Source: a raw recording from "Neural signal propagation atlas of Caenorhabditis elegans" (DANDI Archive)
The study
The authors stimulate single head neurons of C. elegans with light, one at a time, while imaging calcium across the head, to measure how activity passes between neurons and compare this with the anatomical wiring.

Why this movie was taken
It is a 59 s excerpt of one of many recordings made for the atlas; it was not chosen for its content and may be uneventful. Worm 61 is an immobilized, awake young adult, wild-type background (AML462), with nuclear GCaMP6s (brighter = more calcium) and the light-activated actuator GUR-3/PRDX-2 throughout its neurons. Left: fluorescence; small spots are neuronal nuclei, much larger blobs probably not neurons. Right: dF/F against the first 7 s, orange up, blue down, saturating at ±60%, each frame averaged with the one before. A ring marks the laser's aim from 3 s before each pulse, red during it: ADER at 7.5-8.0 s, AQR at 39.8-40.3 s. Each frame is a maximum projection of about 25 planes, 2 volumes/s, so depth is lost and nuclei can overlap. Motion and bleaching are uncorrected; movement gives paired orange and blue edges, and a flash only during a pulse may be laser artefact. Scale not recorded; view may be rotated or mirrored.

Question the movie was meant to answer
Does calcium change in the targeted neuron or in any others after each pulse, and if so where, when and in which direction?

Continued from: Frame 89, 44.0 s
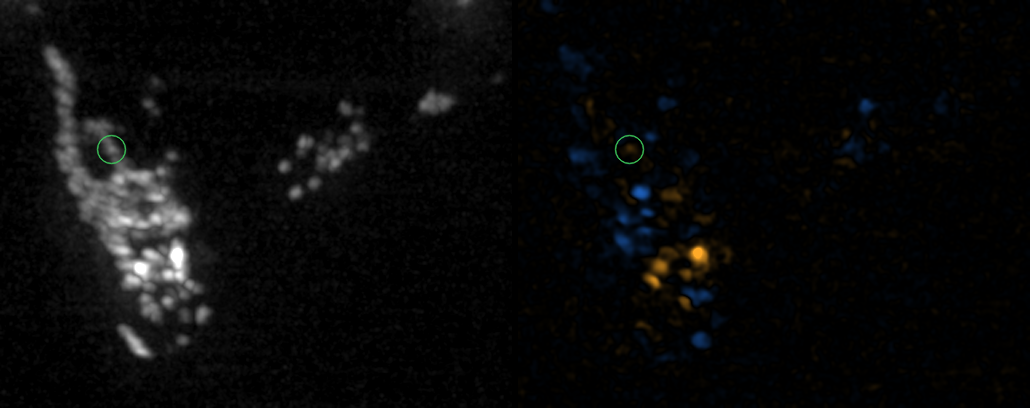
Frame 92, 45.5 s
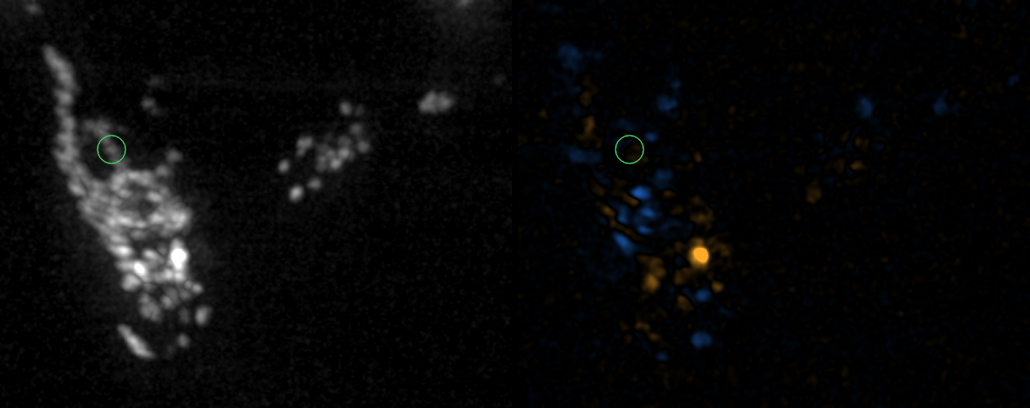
AQR's small increase ebbs: its nucleus is still raised at 44.5 s, then comes close to its pre-pulse level by 45.0–45.5 s, while a faint dF/F trace remains at one edge of the ring. More than five seconds after its pulse AQR has shown no large, late rise like ADER's, so GUR-3/PRDX-2 drive seems weaker here, perhaps from lower expression or imperfect aim. Whether the response has ended or is only fluctuating cannot be told from two volumes.

The deep nucleus is not subsiding. Its increase grows again through 45.5 s, past the display's limit at its centre, while the two spots across the deep ganglion weaken. This divergence supports a sustained calcium event in that neuron, still probably spontaneous because it began before the pulse.

Paired streaks return among the decreases near AQR and nuclei there rearrange in raw fluorescence, indicating renewed movement. The separate group shows only faint, scattered changes, and no new inhibition is evident.

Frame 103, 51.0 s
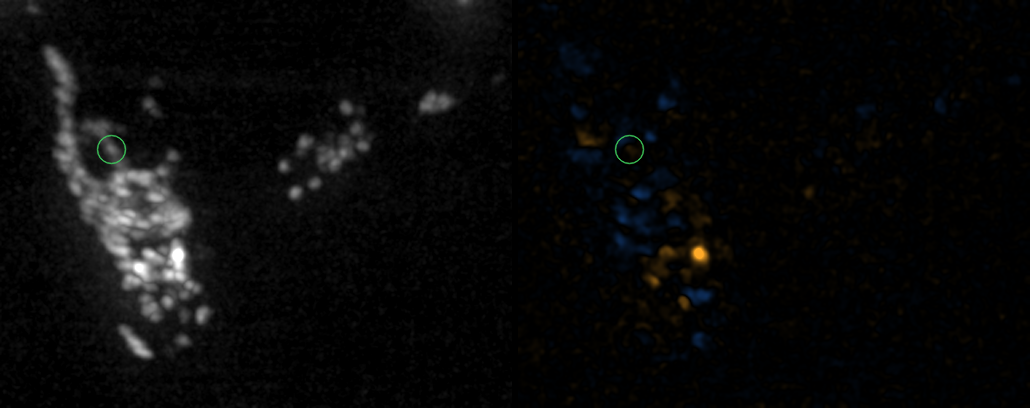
AQR's small response returns and then runs down: its nucleus averages about 20% above the pre-pulse level from 46.0 to 48.5 s, peaking at 46.5 s, and is back near that level at 49.0–50.0 s, with one more flicker at 51.0 s. The ebb at 45.5 s was therefore a fluctuation within a weak rise lasting about eight seconds, as brief or inefficient GUR-3/PRDX-2 drive could produce.

The deep neuron's sustained calcium event is probably beginning to subside, as its nucleus clears calcium and GCaMP6s slowly releases it. Its dF/F increase stays near the display limit through 48.0 s, then narrows gradually to 51.0 s. Its onset before the pulse still points to spontaneous activity.

Streaks among the decreases near AQR return at 48.0 and 50.0 s, so slight movement continues. A nucleus in the separate group brightens at 48.0 s, is lost at 49.0 s and returns weakly, which fits that motion better than a relayed reply.

The decreases near AQR and in the small far nucleus soften by 51.0 s; the nucleus just inside the ganglion regains about half of what it had lost. Bleaching cannot reverse, so partly recovering calcium or movement in depth must contribute.

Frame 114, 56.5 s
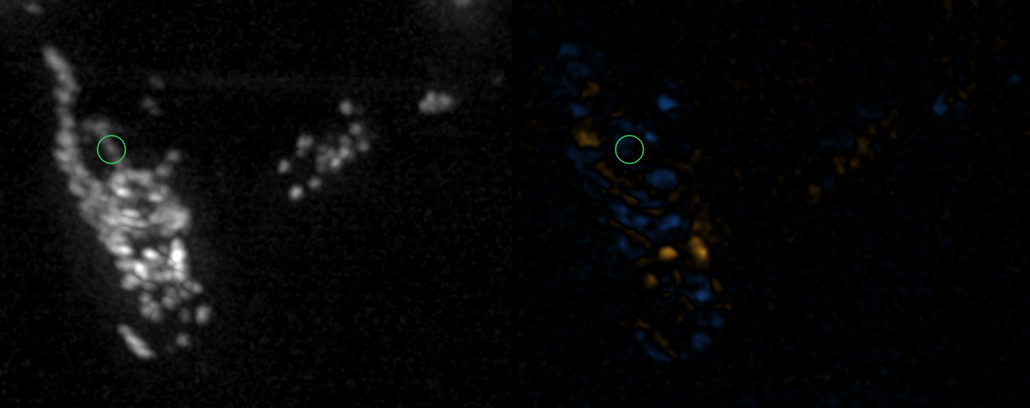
The deep neuron is now ending its calcium event, probably as its depolarization stops and the nucleus clears calcium. Its increase is still strong at 52.0 s, so the main fall comes after the narrowing I described at 51.0 s: from 53.0 s it drops to 35–40% by 55.5 s, close to its level before the event, and the nucleus is also dimmer in raw GCaMP6s fluorescence. A rise starting before AQR's pulse and lasting about 15 s fits spontaneous activity. The broader, elongated remnant at 56.5 s is probably displacement, not a new rise.

AQR is raised only weakly and on and off through 55.0 s, and from 56.0 s it is back at or below its pre-pulse level, so whatever drive it received has ended.

A neighbour across the deep ganglion brightens at 54.5–56.5 s after a dip at 54.0 s. Streaks run through the ganglion at 54.0 and 56.5 s, while the separate group first dims, then brightens, so movement explains these quick changes better than a relay. The decreases near AQR continue to recover. The small far nucleus dips again at 52.0 s but then stays near 30% below its start, shallower than its earlier loss of almost half, so its partial recovery holds.

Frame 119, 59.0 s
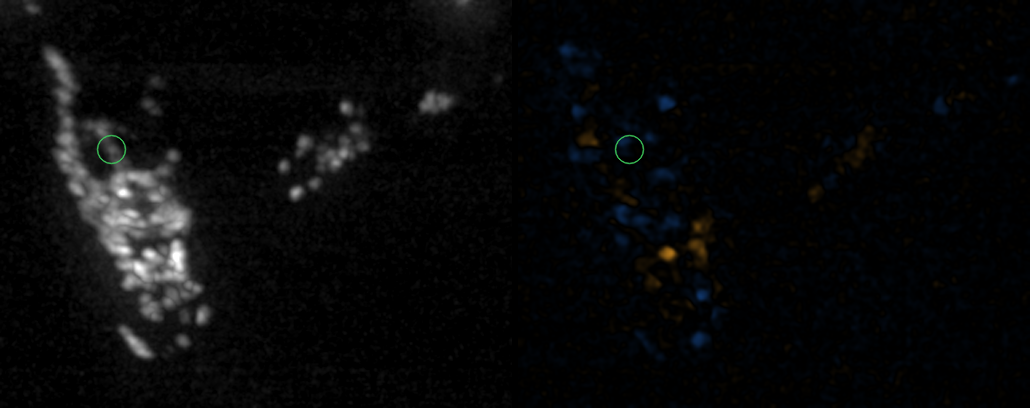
The head nervous system ends the recording with AQR at rest, about 19 s after its pulse: its nucleus is flat or slightly below its starting level, so its weak calcium rise is over.

The deep neuron does not fire again. Its remnant peaks briefly at 58.0 s, then breaks into a diffuse, modest increase by 59.0 s. The neighbour across the ganglion does the opposite, weakening at 57.5–58.0 s and peaking at 58.5 s, and the separate group's faint increase disappears and returns with it. Such reversals within a second are faster than nuclear GCaMP6s usually decays, and similar volume-to-volume flicker runs through the whole recording, so slight movement or sampling in depth is likely, although the neighbour's underlying rise could include some calcium.

Several of the lasting decreases have ended: the nucleus just inside the ganglion from the targets, one near it and the dimmed nucleus in the separate group are back at about their starting brightness, while the small far nucleus stays about 30% down. Lowered calcium that recovers would look like this, but no link to either pulse is shown. Overall, ADER gives a large, delayed, sustained rise and AQR a small, earlier one, each from one pulse; no follower of either target is established.

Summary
The head neurons carry GUR-3/PRDX-2, a system that pharyngeal I2 neurons use to sense peroxide and light (PMC9521893); driven here, it should depolarize the cell, calcium then enters, and GCaMP6s reports it in the nucleus. The network was quiet until ADER's pulse (7.5–8.0 s). ADER showed a small signal, probably mostly laser light, that was nearly gone by 9.5 s. It then rose sharply at 11.5–12.0 s to more than twice its resting brightness, declined from about 19 s, held near 50% at 25–28.5 s and was near rest by 35.0 s. Weak, unsteady increases appeared deeper in the ganglion, and several single nuclei dimmed. At 36.0 s a brief twitch dimmed the whole head for one volume. One bright deep nucleus, raised since about 18.5 s, rose much further from 39–39.5 s, just before AQR's pulse (39.8–40.3 s), stayed high past 52.0 s and fell back to about its earlier level by 55.5 s, probably a spontaneous event. AQR brightened by about 20% on average from its pulse to 48.5 s, clearest at 41.0–41.5, 44.0 and 46.5 s, and was flat or slightly decreased from 56.0 s.

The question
The movie answers this partly. ADER's calcium increased about four seconds after its pulse and outlasted it by over 20 s, so the signal is not laser light. AQR's nucleus also increased, much less and without ADER's delay: it had been steady for 40 s, then gave the most consistent rise of any nucleus in the head after the pulse, without moving sideways. I am fairly sure AQR brightened, and moderately sure the pulse caused it. With one pulse each, spontaneous rises cannot be excluded. No follower is established. Deep increases at 18–28 s could be slow excitation but lie among crowded nuclei, and the strong deep rise began before AQR's pulse. Decreases beside ADER, in the small far nucleus and in one nucleus of the separate group reached 40–55% by about 30–34 s, while the whole head lost only about 3%, so bleaching is not the cause. Calcium may have fallen in these neurons, but their timing does not follow either target, so inhibition by ADER or AQR is not shown.

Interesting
ADER rose late and strongly, AQR early and weakly. Different GUR-3/PRDX-2 drive, lingering peroxide, aim or delayed nuclear calcium could cause this. In another recording of the dataset a targeted ASJL neuron also climbed over several seconds. I am moderately sure of the time courses, less of their cause. Repeated pulses, a worm lacking the actuator, and cytoplasmic beside nuclear GCaMP would test it.

The nucleus just inside the ganglion from the targets lost about half its brightness by 30–34 s and had regained it by 59.0 s, and a nucleus in the separate group did much the same. Both stayed in place, as did the isolated far nucleus, which recovered only partly. Reversible calcium decreases are a fair explanation; leaving the imaged depth is the main alternative. My confidence in a calcium change is moderate, in a link to ADER low. Tracking them in the full volumes against a calcium-insensitive nuclear marker would decide.

The deep neuron's event of roughly 15 s began before AQR's pulse, on top of a slow increase that had built up in the same place since about 18.5 s. I am fairly sure the event was real, but unsure of the neuron's identity and of whether the slow build-up is calcium or movement. Longer unstimulated recordings with NeuroPAL identification would test this.

